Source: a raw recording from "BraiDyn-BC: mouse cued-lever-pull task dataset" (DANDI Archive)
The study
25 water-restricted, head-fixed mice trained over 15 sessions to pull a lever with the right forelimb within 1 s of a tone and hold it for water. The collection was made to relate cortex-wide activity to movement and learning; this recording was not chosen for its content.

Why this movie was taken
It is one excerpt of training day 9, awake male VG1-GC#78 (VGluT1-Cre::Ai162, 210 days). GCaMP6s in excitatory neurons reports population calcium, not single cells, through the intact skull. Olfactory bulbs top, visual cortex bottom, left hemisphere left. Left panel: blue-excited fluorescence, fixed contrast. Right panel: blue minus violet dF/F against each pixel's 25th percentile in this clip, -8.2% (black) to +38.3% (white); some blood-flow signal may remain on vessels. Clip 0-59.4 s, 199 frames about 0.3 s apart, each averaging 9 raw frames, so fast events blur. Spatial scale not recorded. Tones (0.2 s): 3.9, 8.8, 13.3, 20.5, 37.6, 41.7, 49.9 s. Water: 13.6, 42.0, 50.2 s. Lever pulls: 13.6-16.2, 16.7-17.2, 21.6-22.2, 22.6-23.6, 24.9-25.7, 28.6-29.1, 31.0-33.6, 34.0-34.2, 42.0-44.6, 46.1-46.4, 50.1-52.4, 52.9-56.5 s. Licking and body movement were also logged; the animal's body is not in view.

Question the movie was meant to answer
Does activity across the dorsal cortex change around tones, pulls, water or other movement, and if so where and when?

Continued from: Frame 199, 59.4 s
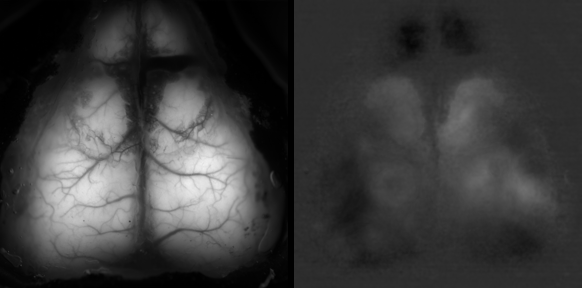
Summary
Excitatory neurons across the dorsal cortex are linked by thalamic, corticocortical and callosal fibres, and GCaMP6s reports their pooled calcium. Here they alternated mainly between two nearly symmetrical states. In the limb-led state, paired patches, probably limb and trunk somatosensory cortex, were active, usually with forelimb arms (0.0, 17.1, 34.2, 45.6, 51.3, 57.0 s). In the frontal-led state, motor areas rose, often with probable whisker barrel or retrosplenial cortex, while limb cortex stayed low (12.3, 19.5, 27.6, 38.1, 49.8 s). A broader activation at 2.7 s and deep troughs at 28.2, 36.6 and 54.6 s also occurred. The limb-led state followed logged body movement closely: in 2 s bins its cores correlated with the load sensor at r = 0.83, averaging about 21% in the most active bins and 2% in the stillest. Anterolateral motor cortex went the other way (r = -0.51), and its surges came mostly in a nearly still mouse without lick contact. Body movement with its sensory feedback therefore probably drives the limb-led state; preparation, whisking or internally driven activity may drive the frontal-led one.

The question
Yes for body movement, only partly for task events. Limb cortex rose within about a second of all three rewarded pulls (by 13.8, 42.9 and 50.7 s), each with licking and high body movement, but also after unrewarded pulls (23.7, 34.2 s) and before any task event (0.0 s). It stayed quiet through most of a pull held with the body still (31.0-33.0 s). The missed tones at 3.9, 8.8 and 20.5 s brought no distinct response; 38.1 s showed a frontal and whisker surge, but the frontal-led state was already present before that tone (36.9 s), as it was before others (12.3, 19.5, 49.5 s). Frontal surges led the lick onsets at 33.2, 42.0, 50.2 and 55.6 s by 0.4 s or less, yet most others had no lick within a second, and frontal cortex fell during sustained licking (42-44.6 s). Water cannot be separated from pulling, licking and movement because they begin almost together. The load link held in clips of this mouse from days 1 and 10 (r = 0.84, 0.57), and limb cortex also followed body movement in another mouse at rest; the negative frontal link was near zero in those two. A single clip cannot address learning.

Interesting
1. The probable forelimb arm was usually stronger on the right, ipsilateral to the pulling limb (16.2, 23.7, 57.0 s), whereas the limb and trunk core was more often slightly stronger on the left. The left paw may brace the body. Moderately sure of the asymmetry, unsure of its cause. Track both paws, record paw force, and map areas by touching each limb.

2. Anterolateral motor cortex sometimes rose before probable barrel cortex (48.3 to 49.5 s; 54.3 to 55.2 s; 57.6 to 59.4 s), and the last barrel rise was only on the right. None of these first steps had a lick contact. Preparation of a mouth movement may precede whisking, or frontal cortex may recruit barrel cortex. Fairly sure of the order, unsure of causation. Film the face, align many events, then silence frontal cortex optogenetically.

3. The olfactory bulbs brightened with the limb-led state, lagging its cores by roughly 0.3-0.6 s, and were deeply depressed in stillness at 40.5 s. Sniffing may change with behavioural state. Low confidence, because the lag also fits blood flow. Record breathing, and repeat in GFP-expressing controls.

